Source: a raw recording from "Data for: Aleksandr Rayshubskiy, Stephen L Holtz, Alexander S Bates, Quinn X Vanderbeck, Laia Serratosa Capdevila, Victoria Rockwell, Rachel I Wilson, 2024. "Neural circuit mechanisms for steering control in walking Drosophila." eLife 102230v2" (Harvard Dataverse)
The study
The authors study neural circuits for steering in walking Drosophila. This part of the deposit is two-photon imaging of the central complex: 177 trials from four experimental and four control flies. Labels suggest pump puffs (presumably ATP) were meant to activate P-EN1 neurons through the ATP-gated channel P2X2 while E-PG compass neurons were imaged; controls lack the P-EN1 driver. All of this is inferred.

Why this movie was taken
It is trial 8 of experimental fly 22, one of many trials and not chosen for its content. Top: green is inferred GCaMP6f in E-PG neurons (brighter when calcium rises); magenta is the red detector, source unknown. Bottom: green dF/F of the same field, black-red-yellow-white for 0 to 3.3, relative to each pixel's 20th percentile. Inferred puffs at 3.3, 10.5, 24.1, 33.2, 43.3 and 53.5 s; site and dose unrecorded. 250 frames, 0.2421 s apart, 0 to 60.5 s. Each frame averages 3 volumes of 16 planes, so depths overlap. Smoothed, no motion correction: brain movement can also change dF/F. The neuropil is not named (possibly the ellipsoid body); orientation and scale are unknown. Walking is not shown.

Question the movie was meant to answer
Does the level or position of E-PG calcium signal change over the trial, and does any change relate to the puffs?

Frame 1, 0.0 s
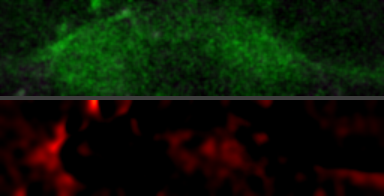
E-PG neurons are the fly's compass cells. Other work shows that each E-PG receives input in one wedge of the ellipsoid body and sends axons to the protocerebral bridge and gall (PMC5440168). Recurrent excitation and broad inhibition sustain one local "bump" of activity, whose position tracks heading. P-EN1 neurons take E-PG input in the protocerebral bridge and project back to the ellipsoid body with an offset, so they push the bump around as the fly turns. If ATP opens P2X2 channels in P-EN1 here, cation entry should excite them and could move or strengthen the E-PG bump.

Before the first inferred puff, the E-PG population looks weakly active, with no compact, dominant bump. GCaMP fills two diffuse lobes of neuropil joined by a dimmer strip (called the bridge from here on, and distinct from the protocerebral bridge), probably intermingled E-PG arbors, but much of this brightness may be resting fluorescence. The broader lobe's interior sits near or below its own baseline in dF/F. Modest elevations lie along that lobe's outer flank, between the lobes and on a thin process leaving the other lobe. The whole neuropil sits displaced sideways from its usual position, which accounts for most of the bright flank. The patch between the lobes is less certain and could be low-level calcium activity, so I would not read a heading from it.

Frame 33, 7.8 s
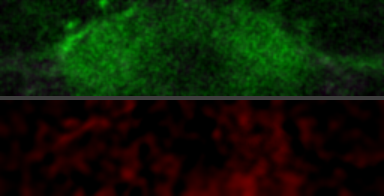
The E-PG population's activity moved low in the narrower lobe right after the first inferred puff, as an earlier bump was already fading. By 1.2 s a modest, broad calcium elevation occupied the upper part of the narrower lobe; it peaked near 1.8 s and had lost more than half its strength by 3.1 s, before the puff. At 3.4 s, within a frame of the puff, a faint rise appeared at the bottom of the lobe, and by 3.6 to 3.9 s it was a compact patch as strong as the earlier bump, cut off by the field edge, while the upper part was near baseline. By 5.1 s it was weak, leaving only faint, diffuse elevation by 7.8 s.

Relocation with renewed strength is what P-EN1 drive, offset from the existing bump, could produce. A spontaneous turn could do the same, and one puff cannot separate them; the fading of the upper site cannot be credited to the puff, because it began earlier. Brain movement alone is unlikely: GCaMP brightens locally while the lobes barely shift, although the edge signals on the other lobe probably are movement. The rapid fading suggests that drive was brief, or that activity left the imaged region.

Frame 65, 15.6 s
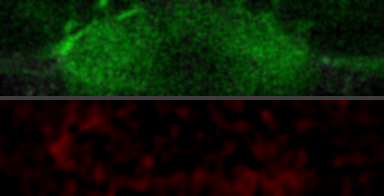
E-PG activity moved from one lobe to the other without a puff, then returned within half a second of the second one. By 9.0 s, well after the first puff and before the second, calcium had risen broadly along the broader lobe's lower inner margin while the narrower lobe dropped below baseline. This reciprocity is what a single bump held by broad inhibition would show, probably as the fly turned. At 10.4 s that patch had mostly faded and the narrower lobe was still low; the thin rim on the broader lobe's outer edge is movement of the brain.

At 10.7 s, about 0.2 s after the second inferred puff, a faint band appeared along the bottom of the field; at 10.9 s a compact patch lit the lower narrower lobe, and it peaked at 11.2 s where activity appeared after the first puff. It fell by half by 11.7 s, lingered weakly with a small rebound near 14 s, and was a faint band by 15.6 s.

Two puffs have now been followed by the same low patch, peaking about 0.6 to 0.7 s after each. This time activity reached it from the broader lobe's side, not from above, so the shared feature is the destination. That favours P-EN1 drive, although the unprompted shift at 9.0 s, about two-thirds as strong, shows that activity also moves by itself.

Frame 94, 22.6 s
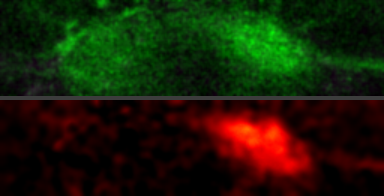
The E-PG bump travelled on its own here, then became a strong, compact peak, all between inferred puffs. Calcium gathered at the bottom of the narrower lobe by 18.0 s. A second later it lay along the broader lobe's lower inner margin while the narrower lobe fell below baseline, and by 20.2 s it was faint. It was back low in the narrower lobe at 21.4 s, and at 22.6 s it filled that lobe's upper and middle parts, far brighter.

Successive neighbouring positions fit one bump sliding through adjoining wedges, probably as the fly turned, with inhibition quieting the rest. The thin rims at 16.8 and 21.4 s mark brain movement, which may inflate the lower patch at 21.4 s, but the 22.6 s peak also brightens in GCaMP itself without comparable displacement.

This surge comes about 12 s after the second puff and before the third, so bump strength is not set by puffs. The lower narrower lobe also lights up without a puff, but only briefly and about half as strongly as after the second puff, so this weakens the case for P-EN1 drive only a little.

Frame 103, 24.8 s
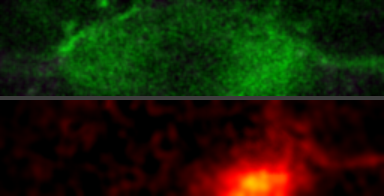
The E-PG bump held its place until the third inferred puff, then moved to the lower part of the same lobe within about 0.7 s. From 22.6 to 24.1 s, calcium stayed high in the narrower lobe's upper and middle parts, dimming slightly after 22.8 s. At 24.3 s, just after the puff, a weak rise appeared below while the upper peak persisted. By 24.8 s the upper part had nearly emptied and a brighter, compact peak sat below, cut off by the field edge. GCaMP itself shifts the same way while the broader lobe stays put, so brain movement is an unlikely cause.

P-EN1 excitation could do this by driving E-PGs beside the bump while broad inhibition silences the old site. The brief overlap fits either a fast slide or a new peak outcompeting the old.

All three puffs have now been followed within about 0.8 s by a peak low in this lobe, from a fading upper bump, from the broader lobe's side and now from a strong upper bump. That common timing and place supports P-EN1 drive, although a spontaneous turn remains possible for any one of them.

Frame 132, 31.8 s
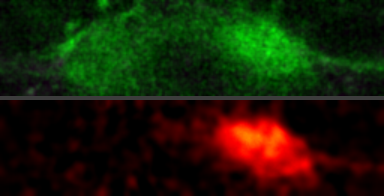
The E-PG bump's displacement after the third inferred puff was short-lived. The low peak weakened from 25.0 s, and by 26.0 s, about 2 s after the puff, calcium filled the whole narrower lobe, strongest in its upper and middle parts; the bottom then faded by 27 s, leaving the bump near its pre-puff site. If P-EN1 drive caused the shift, the push probably ended and either visual input or a turn by the fly brought the bump back; in other work flies make a corrective turn after a visual cue jump displaces the bump (PMC10881393). A spontaneous turn out and back would look the same.

Activity then fell sharply, nearly to baseline by 27.7 s. It flickered in this lobe, recovering to about half strength from 28.2 to 29.2 s and spreading lower as it faded by 30.3 s, before a strong upper-to-middle peak returned at 31.8 s, before the fourth puff. GCaMP brightens there without comparable movement of the broader lobe, so firing probably rose. In other work bump strength varies with turning speed (PMC5440168), so the fly may have slowed and then moved again. Strength therefore varies without puffs, leaving the rapid shift in position as the better evidence for P-EN1 drive.

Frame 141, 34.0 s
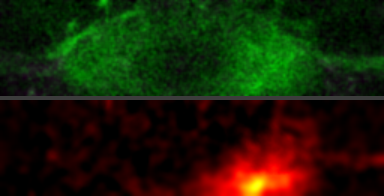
The E-PG bump jumped to the lower part of the narrower lobe within about 0.8 s of the fourth inferred puff, repeating the response to the third. Until 33.3 s it stayed in the upper and middle parts, strongest around 32.1 to 33.0 s and briefly reaching toward the other lobe at 32.6 s. By 33.5 s the old site had dimmed sharply, and weak calcium spread down the lobe to a small patch at its bottom. By 34.0 s the upper part was nearly empty and a compact peak sat below, cut off by the field edge.

GCaMP brightens low while the broader lobe stays put, so firing probably moved. The dim, spread-out intermediate suggests one peak replacing another under shared inhibition, but frame averaging and slow calcium decay could blur a fast slide.

Two similar shifts from similar starting positions, with closely matched delays, strengthen the case for P-EN1 drive. Without walking data or controls, well-timed turns remain possible.

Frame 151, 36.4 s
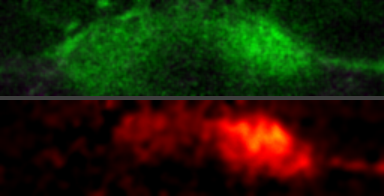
The puff-associated E-PG peak proved transient again, and the bump then re-formed near its pre-puff site. The low peak had halved by 34.5 s, and activity then stayed weak across the lower and middle narrower lobe until 36.0 s. By 36.4 s a strong peak filled the upper and middle parts and the bottom fell to baseline, with a fainter extension along the bridge into the broader lobe's upper inner part. GCaMP brightens substantially there with little displacement of the broader lobe, so firing probably rose.

The rapid fading suits a brief P-EN1 push, though activity could have slipped past the field edge. A ring sustained only by recurrent excitation would tend to keep its new position, so the return probably needed visual input or a turn by the fly. It took about 3 s here versus 2 s after the third puff, with a longer quiet phase, so recovery is less closely tied to puff timing than the initial shift.

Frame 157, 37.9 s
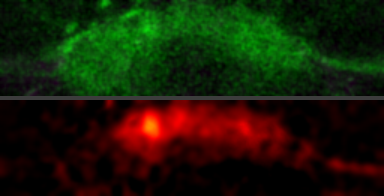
The E-PG bump strengthened, then its peak moved past the bridge into the other lobe without a puff, over 4 s after the fourth one. Calcium in the narrower lobe rose until about 36.9 to 37.2 s while its brightest part edged toward the bridge. It then fell by more than two-thirds, and by 37.9 s a compact peak stood in the broader lobe's upper inner part, with a weak band trailing back. GCaMP itself dims in one lobe and brightens in the other with little displacement, so firing probably moved.

The peak crossed within about a frame, to a site that had been weakly active since 36.4 s, and the bridge carried only moderate calcium and never the peak. That fits a jump between two competing sites at least as well as a slide through neighbouring wedges, such as P-EN neurons would drive during a turn; averaging could blur a fast slide. The direction is opposite to the puff-associated shift down the narrower lobe. Spontaneous movement can therefore be as fast as those shifts, so speed alone is poor evidence for P-EN1 drive; the consistent timing and destination after the four puffs so far matter more.

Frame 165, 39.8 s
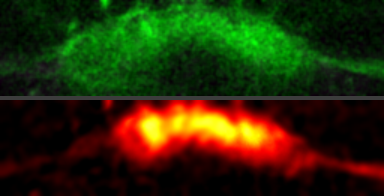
The E-PG bump weakened, then surged into one broad arc spanning both lobes, without a puff. The peak in the broader lobe's upper inner part faded until about 38.6 s, with weak calcium still along the bridge. By 39.1 s that peak was recovering, by 39.6 s it and the bridge were strong, and only at 39.8 s did the narrower lobe's upper part catch up. GCaMP itself brightens across the bridge and narrower lobe with little change in outline, so firing probably rose.

The lower broader lobe stays near baseline, so inhibition probably still confines the bump. The ordered spread suggests activity returning toward the narrower lobe as its gain rose, perhaps with renewed walking or turning. Lingering calcium and frame averaging could make a fast-moving bump look wider. The process leaving the narrower lobe brightens too, perhaps E-PG axons, though movement affects thin structures easily.

This strong surge, over 6 s after the fourth puff, again shows that amplitude alone is poor evidence for P-EN1 drive.

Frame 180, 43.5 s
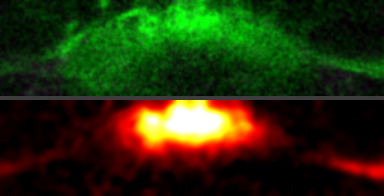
The E-PG bump tightened from a broad arc into one intense peak on the bridge, mostly before the fifth inferred puff. Activity continued its return toward the narrower lobe until 40.3 s, then began to leave it, while the bridge and broader lobe held or rose slightly by 41.1 s. By 41.5 to 41.8 s calcium had surged in the broader lobe's upper inner part and the bridge, and the narrower lobe had fallen to less than half. From 42.3 to 43.5 s the peak settled on the bridge, where it exceeds the display's range, so its true height is unknown. GCaMP brightens there with little change in outline, so firing probably rose.

Stronger recurrent excitation, with inhibition clearing the flanks, would narrow a bump this way; so would a fast turn giving way to a steadier heading. The narrower lobe's outgoing process stays elevated while the lobe beside it is low, so it may carry axons of E-PGs active elsewhere.

At 43.5 s, only 0.2 s after the puff, no downward shift is visible, whereas the third and fourth puffs already showed early changes by then. The bump starts on the bridge this time, so this tests whether P-EN1 drive acts similarly from a new position.

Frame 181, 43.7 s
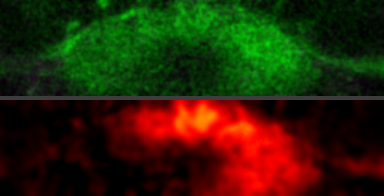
The E-PG bump has begun to break up on the bridge about 0.4 s after the fifth inferred puff, as activity rises down the narrower lobe. Within one frame, calcium on the bridge falls from the top of the scale to a moderate level, and the narrower lobe goes from near baseline to moderately active down to the field edge. GCaMP itself dims and brightens to match, while the broader lobe's outline holds still, so firing probably moved.

So steep a fall suggests the bridge E-PGs nearly stopped firing, probably under broad inhibition recruited by the newly driven cells. The dim, wide pattern resembles the intermediate after the fourth puff; frame averaging could still hide a fast slide.

The direction matches the third and fourth responses despite a different starting site, and the onset is only about a frame later. That strengthens the case for P-EN1 drive, although a well-timed turn remains possible. Where activity settles will help separate a fixed-size push from a fixed destination.

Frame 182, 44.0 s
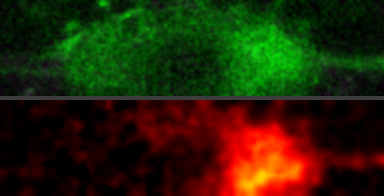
The E-PG bump has re-formed in the narrower lobe about 0.7 s after the fifth inferred puff, completing the transfer that began a frame ago. The bridge between the lobes falls to a weak remnant, while calcium rises through the middle and lower lobe, peaking at its lower inner margin by the field edge. GCaMP itself brightens there as the bridge dims, and the broader lobe stays put, so firing probably moved. Strong new activity beside a nearly silent old site fits recurrent excitation building a winner while broad inhibition suppresses the loser.

The bump travelled farther than after the third and fourth puffs, yet ended in a similar region with a similar delay, and after the second puff activity reached that region from the opposite side. That leans toward a fixed destination, as expected if ATP excites a local subset of P-EN1 cells feeding particular wedges; in other work, local P-EN stimulation in the protocerebral bridge placed the bump predictably. Activity reaches higher in the lobe this time, though, and may still be moving or hidden below the field, so the match is approximate.

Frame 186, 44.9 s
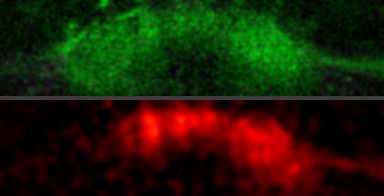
The puff-associated E-PG peak is giving way again, and activity is returning to the bridge and the broader lobe's upper inner part. The peak held its place in the narrower lobe until 44.2 s, so it had briefly settled, then weakened from 44.5 s. By 44.7 s the lower lobe was fading while the bridge rose. By 44.9 s moderate calcium formed an arc across both lobes. GCaMP itself brightens along the bridge as the narrower lobe dims; the outgoing process shifts slightly, but movement that small is unlikely to explain this.

The far patch appears at 44.5 s, before the bridge is strong, which suggests E-PGs near the old site are regaining activity rather than a bump simply sliding back. P-EN1 drive was probably waning, letting visual or other heading input compete, though a turn remains possible. Slowly decaying calcium may exaggerate the overlap. This return starts within about 1.2 s of the puff and is only moderate, much as weak calcium began to reappear at the old site just over a second after the third and fourth puffs, so the displacement is again transient.

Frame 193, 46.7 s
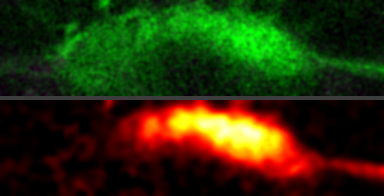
The E-PG population stayed weakly active for about a second, then re-formed a strong bump on the bridge and the narrower lobe's upper and middle parts, about 3 s after the fifth puff. Until 45.7 s the narrower lobe kept fading while modest calcium held in the broader lobe's upper inner part and the bridge. The narrower lobe recovered by 46.2 s, and by 46.7 s the peak neared the top of the scale. GCaMP itself brightens strongly within a steady outline, so firing probably rose.

So abrupt a surge fits recurrent excitation amplifying a weak arc, probably as the fly resumed moving or turning; frame averaging could widen a moving bump. The outgoing process brightens too, consistent with active E-PG axons.

The bump overlaps its pre-puff site but extends down the lobe, so the return is incomplete. Strong re-formation came about 3 s after the puff, as it did after the fourth.

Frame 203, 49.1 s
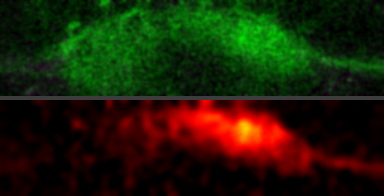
The E-PG bump tightened into the narrower lobe, then weakened there with little net movement, with no puff nearby. By 47.1 s calcium was draining from the bridge while the lobe's upper and middle parts went to the top of the scale, and by 47.4 s a compact peak stood there. Broad inhibition probably trimmed the flank as recurrent excitation sharpened the winner, or the arc was a bump caught sliding. GCaMP itself follows this within a steady outline.

From 47.9 s the peak faded over about a second, apart from a small rebound at 48.6 s, leaving a moderate, wider bump with a weak tail on the bridge. Such a loss of gain in place would suit a fly slowing down, and differs from the puff responses, where the old site empties as a lower one fills. The outgoing process also brightens and fades, as E-PG axons would.

The return I called incomplete at 46.7 s did not continue: the bump left the bridge again, so heading input did not restore its position before the fifth puff, perhaps because the fly turned.

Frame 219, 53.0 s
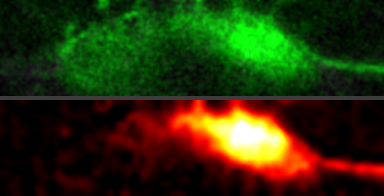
The E-PG bump idled as a moderate, wide arc for about 3 s, then surged into the narrower lobe, just before the sixth inferred puff. By 49.8 s calcium was spreading along the bridge into the broader lobe's upper inner part, and by 51.0 s the arc centred on the bridge. It edged back toward the narrower lobe by 52.2 s. By 53.0 s that lobe's upper and middle parts reached the top of the scale as the broader lobe's share emptied. GCaMP itself brightens strongly within a steady outline, so firing probably rose.

A weak, wide bump would suit low gain in a fly standing still or moving slowly. Renewed walking or turning could then let recurrent excitation and inhibition sharpen it. The outgoing process brightens too, as active E-PG axons would.

The bridge was partly reoccupied, so its loss at 49.1 s was not lasting. The bump now starts near its positions before the third and fourth puffs, but stronger, so the next puff tests whether a strong bump resists displacement.

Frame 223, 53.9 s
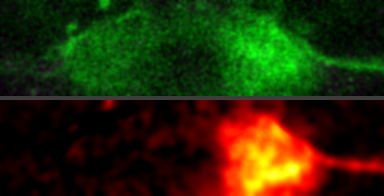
The E-PG bump begins to move down the narrower lobe about 0.4 s after the sixth inferred puff, so its high strength did not prevent displacement. Until 53.7 s the peak held near the top of the scale in the upper and middle lobe, with slight strengthening toward the outgoing process that began before the puff. By 53.9 s this peak has dropped to a moderate level, the bridge has emptied, and calcium has risen down to the field edge. GCaMP itself dims above and brightens below while the broader lobe barely moves, so a pressure-driven shift of the tissue is unlikely to explain this.

So sudden a change favours newly driven lower E-PGs recruiting broad inhibition against the old peak, rather than gradual drift. The mixed pattern could be competition mid-transfer, or averaging over a fast slide.

Direction and delay match the fifth response closely. All six puffs have now been followed within about 0.8 s by activity low in this lobe, stronger than any unprompted activity there. That makes repeated coincidence with spontaneous turns very unlikely and strengthens the case for P-EN1 drive, although a puff-evoked turn is not excluded by this movie.

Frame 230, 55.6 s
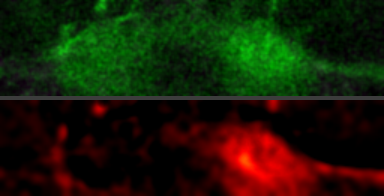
The E-PG bump completed its shift down the narrower lobe about 0.7 s after the sixth inferred puff, then lost the new position within another second. At 54.2 s calcium peaked along the lobe's bottom, cut off by the field edge, as the upper part fell. The low peak persisted at 54.4 s, but by 54.9 s only moderate activity filled the lobe. By 55.2 s the strongest E-PGs were again in the upper and middle parts, near the pre-puff site but much weaker; GCaMP itself follows this up to 55.4 s.

P-EN1 drive probably waned, letting heading input or a turn pull activity back. The upper lobe never fully emptied, so the strong bump may have resisted partly, or its calcium may still have been decaying.

At 55.6 s new rims and a shifted outgoing process point to brain movement, so I would not read the further dimming as lower firing. The repeated timing and destination favour a puff effect, though its route through P-EN1 remains inferred without controls.

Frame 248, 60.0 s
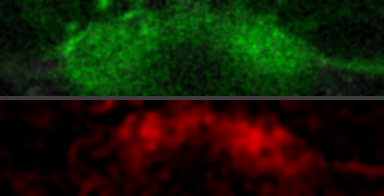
The E-PG bump stayed moderate in the narrower lobe's upper and middle parts for over 3 s, then weakened and widened into an arc, with no puff since the sixth. From 56.4 to 59.3 s its position held, with only small fluctuations in strength. By 60.0 s calcium had dropped in that lobe while rising along the bridge and in the broader lobe's upper inner part. GCaMP itself shifts the same way within a nearly steady outline, so firing probably spread.

Low gain in a fly standing or moving slowly would suit this, since weaker recurrent excitation and inhibition confine the bump less tightly; a slow slide toward the bridge is also possible. The movement rims had cleared by 56.4 s and the bump was still modest, so the decline after the puff was probably real.

The bump regained its approximate pre-puff place without its strength, unlike the strong re-formation about 3 s after the fourth and fifth puffs. The initial shift therefore remains the repeatable puff-linked event, while recovery probably depends on the fly's own state.

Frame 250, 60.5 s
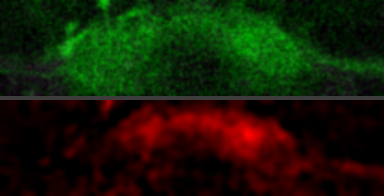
The E-PG population ends the trial as a wide, moderate arc, with little real change over the last half second. Calcium still spans the bridge and the upper inner parts of both lobes. It is slightly stronger along the bridge and at the narrower lobe's inner shoulder, and weaker lower in that lobe. These differences are near frame-to-frame flicker, and GCaMP shows the outgoing process and outer rim shifting slightly, so brain movement may contribute. The strongest activity has not left the narrower lobe, which favours a loosely confined, low-gain bump over a completed slide.

Across the trial, E-PG activity changed in both level and position, often without puffs. The repeatable puff-linked event was a brief rise low in the narrower lobe, peaking within about 0.9 s of every one of the six puffs, weaker after the first two when the whole population was weaker. That fits P-EN1 drive, but walking data would be needed to exclude puff-evoked turns.

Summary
E-PG neurons carry the fly's heading as a local calcium bump, which recurrent excitation sustains, broad inhibition confines and P-EN1 input can shift, according to other work. Here activity began weak (0.0 s), and the first two inferred puffs were each followed by a small, prompt patch low in the narrower lobe (3.9 and 11.2 s). From 22.6 s a strong bump usually occupied the narrower lobe's upper and middle parts (31.8 s) or the bridge between the lobes (43.5 s). It moved and changed strength without puffs, shifting to the other lobe by 37.9 s and surging by 22.6, 39.8 and 53.0 s. After the puffs at 24.1, 33.2, 43.3 and 53.5 s, the old site dimmed and activity rose low in the same lobe within about 0.8 s, then faded or returned over the next one to three seconds. Strong peaks re-formed about 3 s after the fourth and fifth puffs, but not the sixth. A wide, moderate arc closed the trial (60.5 s), probably a low-gain state.

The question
Yes to both parts: E-PG calcium changes in level and position, and one kind of change follows the puffs. All six puffs were followed by a rise low in the narrower lobe, beginning within about 0.4 s and peaking 0.6 to 0.9 s after each (3.9, 11.2, 24.8, 34.0, 44.2 and 54.2 s). The peaks, about 0.8, 1.0, 1.5, 1.6, 1.6 and 2.3 in mean dF/F, exceed the largest unprompted one there (0.6, at 18.0 s). Overall level is poorly tied to puffs, because strong surges occurred without them. In another experimental fly, ten puffs in two trials each produced a large rise at one consistent site; in two trials of one control fly without the P-EN1 driver, the bump moved but no consistent change followed the puffs. P-EN1 drive is therefore the likely cause, but that is one control fly, puff times are inferred, and without walking data a turn evoked through P-EN1 could contribute.

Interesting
First, puffs brought activity to a similar low region from three starting places: the broader lobe's lower inner side (before 10.5 s), the narrower lobe's upper part (24.1, 33.2 and 53.5 s) and the bridge (43.5 s). ATP may excite a local P-EN1 subset that sets a destination, rather than a fixed-size push. Confidence is moderate, because the field edge cuts off the peak. Imaging the whole ring, varying the starting heading and moving the pipette would test this.

Second, the bump switched between intense peaks (43.5 s) and weak, wide arcs (49.1, 60.5 s). Gain may follow walking or arousal. The change is clear; its cause is a guess, and width does not always follow strength, since the 39.8 s arc was strong and wide. Simultaneous walking records would test it.

Third, the narrower lobe's outgoing process was elevated at 43.5 s while the adjacent lobe was near baseline; over the trial it followed activity on the bridge as well as in that lobe. It may hold axons of E-PGs active on the bridge. Confidence is low to moderate, because thin processes are sensitive to movement. Single-cell labelling and motion-corrected imaging could show whose axons these are.

